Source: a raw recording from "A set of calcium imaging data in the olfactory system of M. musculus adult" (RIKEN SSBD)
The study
In vivo two-photon GCaMP imaging of the adult mouse olfactory system (sensory neurons, their axon terminals in glomeruli, mitral/tufted cells), made to compare activity during nasal airflow and during odors at several dilutions.

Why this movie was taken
It is one of many recordings, a full-field one. A living, tracheotomized mouse expresses the calcium sensor GCaMP3 in olfactory bulb mitral/tufted cells (dendrites in glomeruli, inferred). Odor: guaiacol, 1:1000 (inferred from file name); artificial sniffing, one cycle per 0.6 s (inferred). Stimulus times are not recorded; onset near 55 s is inferred from signal timing in sampled trials of the series. Both panels show the same 509 x 509 µm field (1.99 µm per pixel). Left: fluorescence, gray. Right: dF/F against the 48-53 s mean, 4 µm blur: black no change, red +30%, yellow +80%, white +150% or more, blue -25%, cyan -50%. 88 frames, 0.429 s apart, 3-frame running mean, 39.9 to 77.3 s of an 81 s recording. No motion or bleaching correction; detector offset not subtracted. Single sniffs are not resolved; fast flicker or banding may be aliasing.

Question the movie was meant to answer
Does fluorescence in this field change around the presumed odor period, and if so where, when and in which direction?

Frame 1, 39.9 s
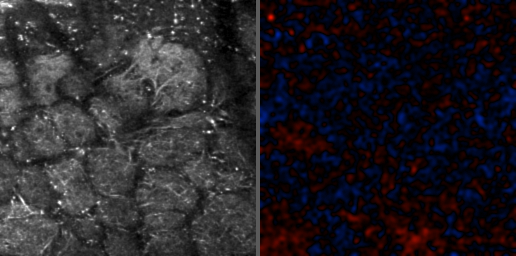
Mitral and tufted cells, the output neurons of the olfactory bulb, fill this field with their GCaMP3-labelled dendrites. Each rounded patch of neuropil, mostly about 100 µm across, is a glomerulus where apical dendrites split into fine tufts. The largest one shows thick dendritic trunks branching inside it. The dark seams between patches are probably unlabelled periglomerular cells, glia and vessels; the scattered bright puncta cannot be identified from this frame.

From other work, sensory axons expressing the same odorant receptor converge on a glomerulus and release glutamate onto these tufts. Local interneurons inhibit the tufts and the sensory terminals, so an odor can raise calcium in some glomeruli and lower it in others. Airflow alone can also drive activity, and here artificial sniffing probably sets that background before guaiacol arrives, presumably near 55 s.

The network now appears to be in this pre-odor state: dF/F is mostly a fine mixture of small rises and falls, as expected from noise. Calcium signal is about 5% above the later baseline in one of two adjoining glomeruli left of the largest one, the member farther from it, and in several along the lower edge. That may be ongoing or airflow-driven activity, but slow drift, focus change or bleaching could produce the same weak difference.

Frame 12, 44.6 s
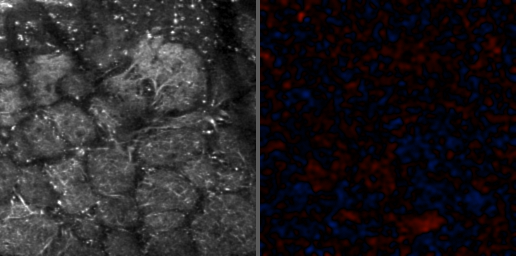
The bulb is already being driven before the presumed odor, probably by the artificial sniffs. The mottled glomerulus diagonally below the adjoining pair rises by about 8% across most of its neuropil at about 40.8, 42.5 and 43.8 s, and glomeruli nearer the lower edge follow each time, one frame later. This beat of about 1.5 s is what a 0.6 s sniff becomes when sampled every 0.43 s, and lower glomeruli are scanned later in each frame, so the delay fits one shared sniff-locked drive. Frame averaging also shrinks it, so the true modulation is probably larger.

In other work, air moving over the nasal lining entrains sensory neurons even without odor, at least partly through mechanosensation [PMC7378796]. Glomeruli differ in how strongly they follow: the mottled one pulses clearly, while the largest shows no coherent response.

A small oval glomerulus near the lower edge does not keep this beat. Its calcium climbs from 43.3 s to about +9% at 44.2 s and is still up, which looks more like a slow burst of its own tufts, perhaps led by external tufted cells. The earlier elevation beside the largest glomerulus has gone. The rises follow glomerular outlines while the dendrites hold still, so bleaching or a uniform focus shift is a poor explanation.

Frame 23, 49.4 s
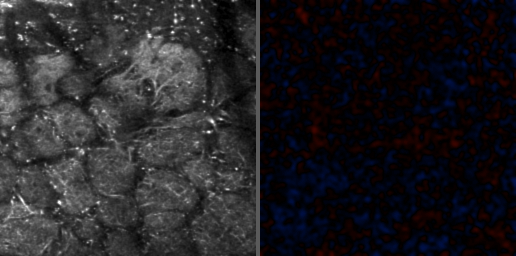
The weak sniff-linked rhythm continues, so the bulb is still in its pre-odor state. The mottled glomerulus rises again at about 45.5, 46.8 and 48.5 s, keeping its beat of roughly 1.5 s, and its lower neighbours rise with it or a frame later. By 46.8 s the flattened glomerulus under the dendrite bundle and others along the lower edge are up by about 4%, and most of this fades by 47.6 s. The changing set of active glomeruli therefore need not mean separate drives: one airflow rhythm, caught at a different sniff phase by each scan line, would light different heights of the field in turn.

The small oval glomerulus has fallen back by 45.5 s, making its rise a transient of about two seconds, slower than the shared beat and probably intrinsic bursting.

A dip of a few percent from about 45.5 to 47.6 s lies along the seam between the largest glomerulus and the bundle. At its strongest it belongs to a band crossing much of the field at that height while the dendrites stay put, so scan timing of the sniff rhythm or a brief disturbance fits better than local inhibition.

The quiet map at 49.4 s is partly built in, because this moment falls within the baseline average.

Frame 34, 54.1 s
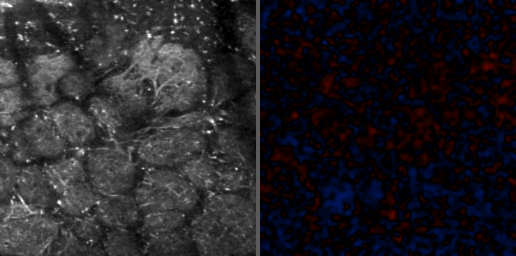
The bulb still shows only weak, short-lived fluctuations and no clear odor response by 54.1 s. Calcium signal rises around 50.2 s across several lower glomeruli, most clearly in the small one beneath the round central glomerulus, and is gone by 51.1 s. Around 52.4 s, the mottled glomerulus and its lower neighbours dip together by about 3 to 5%. At 53.2 s its upper part is raised again, in step with its earlier rises at about 49.8 and 51.5 s, while its lower part stays down and is still low at 54.1 s.

These rises and dips are best read as the airflow-driven rhythm, sampled by scan lines at different sniff phases: they recur about every 1.5 s and span neighbouring glomeruli in broad bands. The lower part's longer dip does not follow that beat and may be a pause in its own tuft activity, so the patch may hold two glomeruli, though the difference is close to the noise. Such dips are relative to the baseline average and need not mean active inhibition. The largest glomerulus remains without a coherent change.

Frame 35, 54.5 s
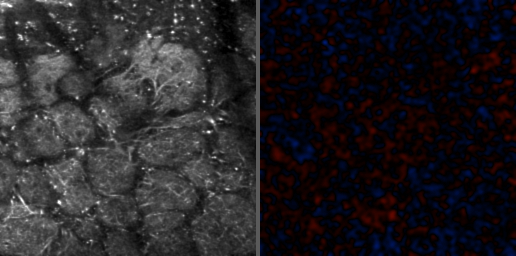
The bulb is still in its pre-odor state at 54.5 s, with no glomerulus showing a sustained response to guaiacol. The dip in the lower part of the mottled glomerulus has filled in, and calcium in the small glomerulus beneath the round central one is slightly raised across much of its neuropil. A weak dip now covers the lower part of a glomerulus near the mottled one. The largest glomerulus, with its branching dendrites, stays near baseline.

The quick recovery suggests that the mottled glomerulus's tufts had briefly paused and then returned to their usual level. It gives little support for lasting inhibition, and it weakens my suggestion that this patch holds two glomeruli. The small glomerulus's rise probably reflects renewed bursting or airflow-driven input. It resembles that glomerulus's brief rise near 50.2 s, so only persistence or growth would suggest an odor response. Changes this small could also be noise or aliased sniff-locked activity.

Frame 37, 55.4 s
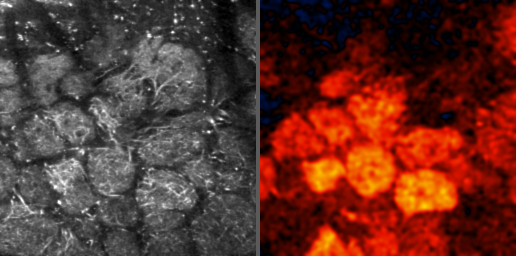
The bulb has now begun what is very probably its guaiacol response. By 54.9 s, calcium rises in the upper part of the mottled glomerulus, the streaked glomerulus below the flattened one and another at the lower edge. By 55.4 s, the round central, flattened and paired glomeruli and the dim one beside the largest have joined; the strongest average +50 to +60%, while the largest glomerulus rises only about 5%.

Receptor neurons sensitive to guaiacol probably release glutamate onto these tufts, with external tufted cells amplifying the input. The earliest glomeruli may have more sensitive receptors. Onset order is uncertain, because frame averaging lets 54.9 s borrow signal from the next frame and lower glomeruli are scanned later. But the mottled glomerulus's upper part leads the round one at a similar height, so a lag of less than about 0.4 s, within one sniff, is probably real.

Only the mottled patch's upper part responds strongly, which restores my two-glomeruli suggestion. The small glomerulus beneath the round one rises only weakly, so its earlier flicker was probably not odor onset. Faint signal in the seams may be out-of-focus light.

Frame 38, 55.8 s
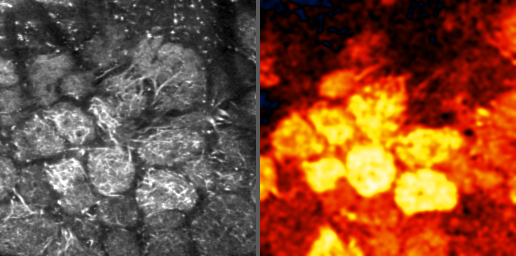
The guaiacol response is still building: already recruited glomeruli gain more calcium, and weaker ones join. In about 0.4 s, the round central, streaked and mottled upper glomeruli pass +100%, the flattened one and the pair's inner member reach roughly +80%, and the outer member and the dim glomerulus roughly +60%. Their tufts also brighten in raw fluorescence without moving, which supports calcium entry over a focus shift.

Only one or two sniffs have passed since onset, so strong receptor input per sniff, probably amplified by tufted cells, must drive the climb, although frame averaging smooths it. The mottled glomerulus's upper part led but gained less, and the round one has overtaken it. Early onset therefore does not predict the largest response, perhaps because local inhibition or sensor saturation limits it.

Selectivity persists: the largest glomerulus and the mottled patch's lower part remain much weaker. A dim glomerulus above the largest one is weakly recruited, to about +20%. Fine processes beside the largest glomerulus now rise as threads, suggesting that dendrites between glomeruli are active too. The diffuse rise toward the right probably mixes weak responses with out-of-focus light.

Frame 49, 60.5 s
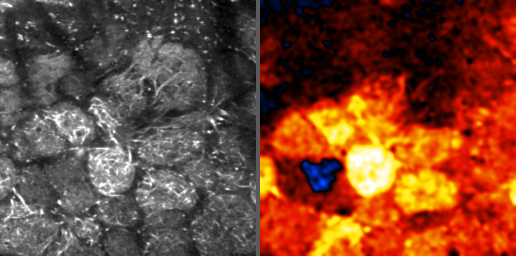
The guaiacol response peaks near 56.2 s, then splits: some glomeruli hold their calcium, while others shut off. The round central glomerulus reaches about +150% and stays above +120%. The streaked, flattened and paired glomeruli decline gradually but remain well above baseline.

The mottled patch's upper part, the early leader, instead collapses, from over +120% at 56.2 s to about +40% at 57.5 s and baseline by 58.8 s. By 60.5 s it averages a little over 10% below baseline, its darkest neuropil roughly 25%, and its bright tufts dim in raw fluorescence. The sharply bounded drop beside unmoved neighbours argues against defocus and strongly supports two glomeruli in this patch.

Because GCaMP3 can fall this fast, calcium entry probably continues in the sustained glomeruli. The undershoot probably means that its background activity is silenced, by lost sensory drive, periglomerular or granule-cell inhibition, or intrinsic after-hyperpolarization. In other work, calcium suppression in mitral/tufted cells nearly always came with a fall in glutamate input [PMC8059884], which favours lost drive.

The dim glomerulus beside the largest and its adjoining threads also fade by 57.5 s, but without a comparable undershoot; those threads probably belong to its own cells. The one above the largest keeps only a weak, steady elevation of about +10%.

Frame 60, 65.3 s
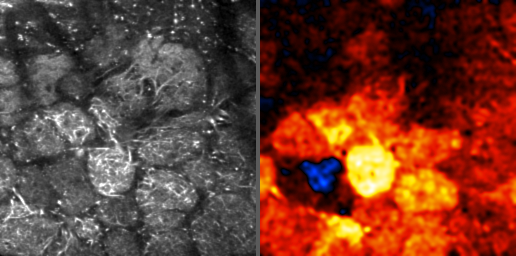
The guaiacol response is now in a slow decline, with no sign yet of a switch-off. Calcium eases gradually in the round central, streaked and flattened glomeruli but stays well above baseline, and the round one is still the strongest, pulsing weakly at the sniff-linked beat. Receptor adaptation, synaptic depression and presynaptic inhibition of sensory terminals could each weaken the drive. Bleaching may add a little, but cannot explain why glomeruli differ so much. Small spots in the streaked glomerulus persist as the neuropil around them fades, so some tuft branches or local cells may stay more active.

The small oval glomerulus does the opposite: from about +20% it climbs in steps to about +50% by 64.8 s, while its neighbours fade. Facilitating input or slowly building tufted-cell excitation could do this.

The mottled patch's upper part keeps sinking, from about 13% to 17% below baseline on average. Its pre-odor sniff-linked beat is also nearly gone, so airflow-driven activity has probably been silenced. Suppression that deepens for seconds after a brief burst favours continuing inhibition or lost drive over the after-hyperpolarization I raised earlier. Its lower neighbour drifts closer to baseline, with only tiny dips at the edges.

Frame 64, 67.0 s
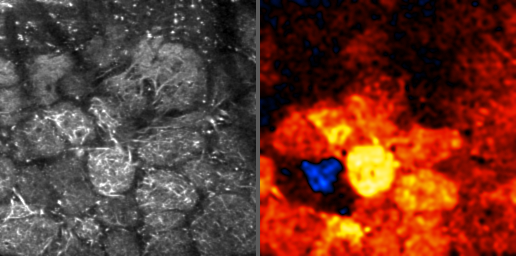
The guaiacol response keeps declining slowly, with no glomerulus switching off or newly recruited. The round central glomerulus slips a little but still leads, at roughly +95%, and the streaked and paired glomeruli ease slightly. The flattened glomerulus barely changes, and a small spot at its far edge stays brighter than its neuropil, perhaps a more active tuft branch or local cell. The small oval glomerulus holds the calcium it gained, wavering between +40 and +50%. Because decline is shallow and uneven, continuing odor drive with gradual adaptation or presynaptic inhibition fits better than simple indicator decay after the odor has gone.

The mottled patch's upper part stays suppressed, with the same sharp outline and no recovery, so whatever silences it is probably still engaged while its neighbours are excited. The largest glomerulus remains near baseline, its scattered small dips no bigger than noise, and the dim glomerulus above it keeps its weak elevation.

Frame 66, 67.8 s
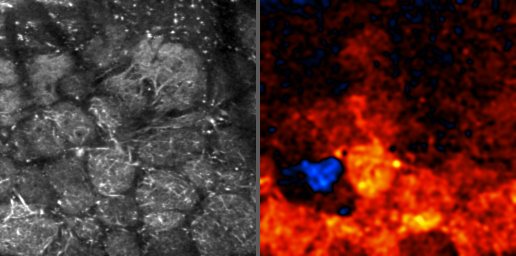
The guaiacol response is now switching off, abruptly after the long shallow decline, probably because odor delivery has ended. Within 0.8 s the flattened glomerulus drops to near baseline and the pair nearly does. The round central and streaked ones each lose nearly half their elevation. The dendrites stay in place, so calcium entry has probably stopped or fallen sharply in the fast-falling glomeruli; in the round one, which starts highest, part of the remaining signal may be calcium clearance and GCaMP3 decay.

Offset is not uniform. The small oval glomerulus beneath the streaked one rises from about +50% to +70%, and several lower glomeruli hold or gain slightly, while one at the lower edge falls most of the way to baseline. The oval one was already climbing while the odor response was sustained, so release from lateral inhibition at offset cannot be the whole cause; slowly building tufted-cell excitation could be, with release adding the last step.

The mottled patch's upper part stays suppressed and even deepens slightly, and the dip extends a little away from the round glomerulus. Its suppression therefore has not lifted with the loss of excitation, perhaps because inhibition decays slowly or its sensory drive is still missing.

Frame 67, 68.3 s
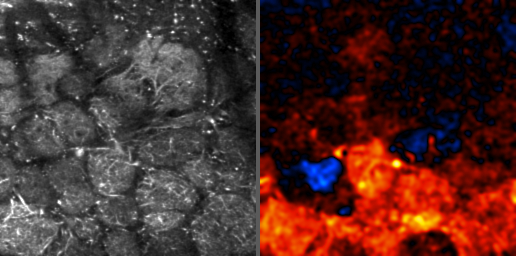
The switch-off continues unevenly, and the flattened glomerulus has now gone past baseline into a mild undershoot. Its neuropil falls below its pre-odor calcium within its own outline while its neighbours stay high, so its tufts are probably less active than before guaiacol. Post-excitatory hyperpolarization or lingering inhibition could do this. The mottled patch's upper part, whose suppression began during the odor and still holds, seems to follow a different rule.

The round central glomerulus eases further, and the threads above it and the weak elevation around the pair fade toward baseline. The streaked, small oval and several lower glomeruli barely decline. Because GCaMP3 in the flattened glomerulus cleared so quickly, I gave slow indicator decay too much weight at 67.8 s: these glomeruli probably still have calcium entry, from afterdischarge or lingering odor. The lower-edge glomerulus stays near baseline among them, so the persistence is not simply a regional glow, although sniff aliasing could still contribute.

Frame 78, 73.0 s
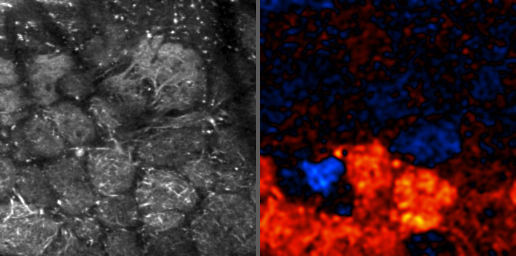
The bulb has settled into an uneven after-response about five seconds after the switch-off. Calcium falls slowly in the round central glomerulus and fades further in the lower-right one, yet the streaked glomerulus holds and is slightly higher by 73.0 s, its tuft branches brighter in raw fluorescence. The small oval one sags to about +50% at 69.1 s, swells to about +75% at 71.7 s and sags again by 72.5 s. Clearance alone cannot raise calcium, so this supports continued firing, perhaps from reverberating tufted-cell excitation or lingering odor; waves this slow are longer than the aliased sniff beat and are probably intrinsic.

The flattened glomerulus's undershoot, about 6 to 8%, has filled its outline. One process inside it stayed high until about 70.0 s and then faded, as did a bright spot beside the round glomerulus; these were probably individual cells or branches with longer discharge or slower calcium clearance. The lower-edge glomerulus also returns to baseline, with parts slightly below.

The mottled patch's upper part remains suppressed. Because several neighbours are still active, lateral inhibition may still have a source, so slow decay of inhibition, my 67.8 s suggestion, is not required.

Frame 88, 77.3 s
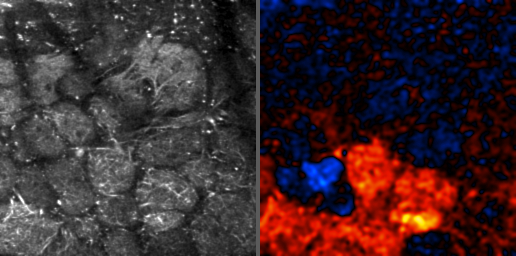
The after-response is becoming more glomerulus-specific, and it outlasts the clip. The small oval glomerulus climbs again to about +85% near 74.3 s, dips to about +65% and rises once more by 76.8 s, while the streaked one directly above it slowly fades. Out-of-focus light from the streaked glomerulus cannot explain that divergence, and waves about 2.5 s apart are slower than the 1.5 s beat that sniff aliasing would give. The oval glomerulus's tufts probably keep firing in slow bursts, through their own excitatory reverberation or lingering odor. The round central and lower glomeruli remain raised, falling only slightly.

Suppression changes too. The flattened glomerulus's undershoot wavers between about 5 and 8% without clear recovery, so its tufts are probably still less active than before guaiacol. The mottled patch's upper part stays low, and from about 75.2 s its lower part and the neighbour on the other side dip more clearly, by about 5 to 7%, through 76.8 s; the lower part then eases slightly. Spreading lateral inhibition or lost airflow-driven input could explain this; slow drift might contribute, but the different time courses argue against it as the sole cause.

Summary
Mitral/tufted cells send apical dendrites into glomeruli, where, from other work, sensory axons excite them and local interneurons restrain them. From 39.9 to 54.5 s, calcium changed only weakly. In the mottled patch and lower glomeruli it beat about every 1.5 s, with the scan-line delays expected of an aliased 0.6 s sniff, so this was very probably airflow-driven activity. From 54.9 s calcium rose in selected glomeruli, very probably in response to guaiacol, and peaked near 56.2 s. The round central glomerulus reached about +150% and declined slowly, while the largest glomerulus changed little. The mottled patch's upper part responded among the first, collapsed to baseline by 58.8 s and then sank gradually to about 20% below it, where it stayed.

Around 67.8 s several glomeruli switched off within a second, probably as odor delivery ended. The flattened glomerulus then undershot by 5 to 8%, whereas the round, streaked and lower glomeruli stayed raised. The small oval glomerulus climbed from about 61 s, during the sustained response, and kept waxing and waning after the switch-off, strongest near 74.3 s. Differences in receptor input, inhibition and intrinsic firing probably combine to give each glomerulus its own time course.

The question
Yes: calcium changes strongly around the presumed odor period, in both directions. The map is near baseline at 54.1 s. Increases begin at 54.9 to 55.4 s, mainly in the central and lower glomeruli, and remain widespread at 60.5 s; many have dropped by 67.8 s. One sharply bounded glomerular area rises among the first, then lies below baseline from about 59 s through 77.3 s. At 77.3 s several glomeruli are still raised and others lie below baseline.

The movie answers where, when and in which direction clearly, but attribution to guaiacol only partly. Two repeat recordings of this field show the same onset and switch-off times, the same reversal and undershoot, and the same rise in the oval glomerulus, so the pattern is tied to the trial and is not chance activity or drift. But stimulus times are unrecorded, onset was itself inferred from signals, and there is no air-only control. Out-of-focus light may inflate the weak, diffuse increases.

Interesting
First, the mottled patch's upper part switches from early excitation to lasting suppression, and its airflow-linked beat disappears as well. Lost sensory drive is a strong candidate, since in other work suppression of mitral/tufted calcium nearly always came with reduced glutamate input [PMC8059884]; lateral inhibition from a few neighbours is the alternative. I am confident of the reversal, unsure of the cause. Imaging its sensory terminals alongside its tufts, then blocking GABA receptors locally, would separate these.

Second, the small oval glomerulus builds slowly while its neighbours fade, then continues in waves roughly 2.5 to 3.5 s apart whose timing differs between repeats. Because the rise begins before the switch-off, it is not simply an off-response; facilitating input, reverberating tufted-cell excitation or lingering odor could drive it. I am confident that the rise is trial-locked, less so of its cause. Recorded valve timing, a photoionization detector and varied odor duration would test it.

Third, the flattened glomerulus falls below baseline while the round and streaked ones stay raised, so offset is set glomerulus by glomerulus. Inhibition or after-hyperpolarization could shape it. I am fairly confident of the divergence, which repeats; drift could affect the undershoot's size. Air-only trials and whole-cell recordings from its tufted cells would help.

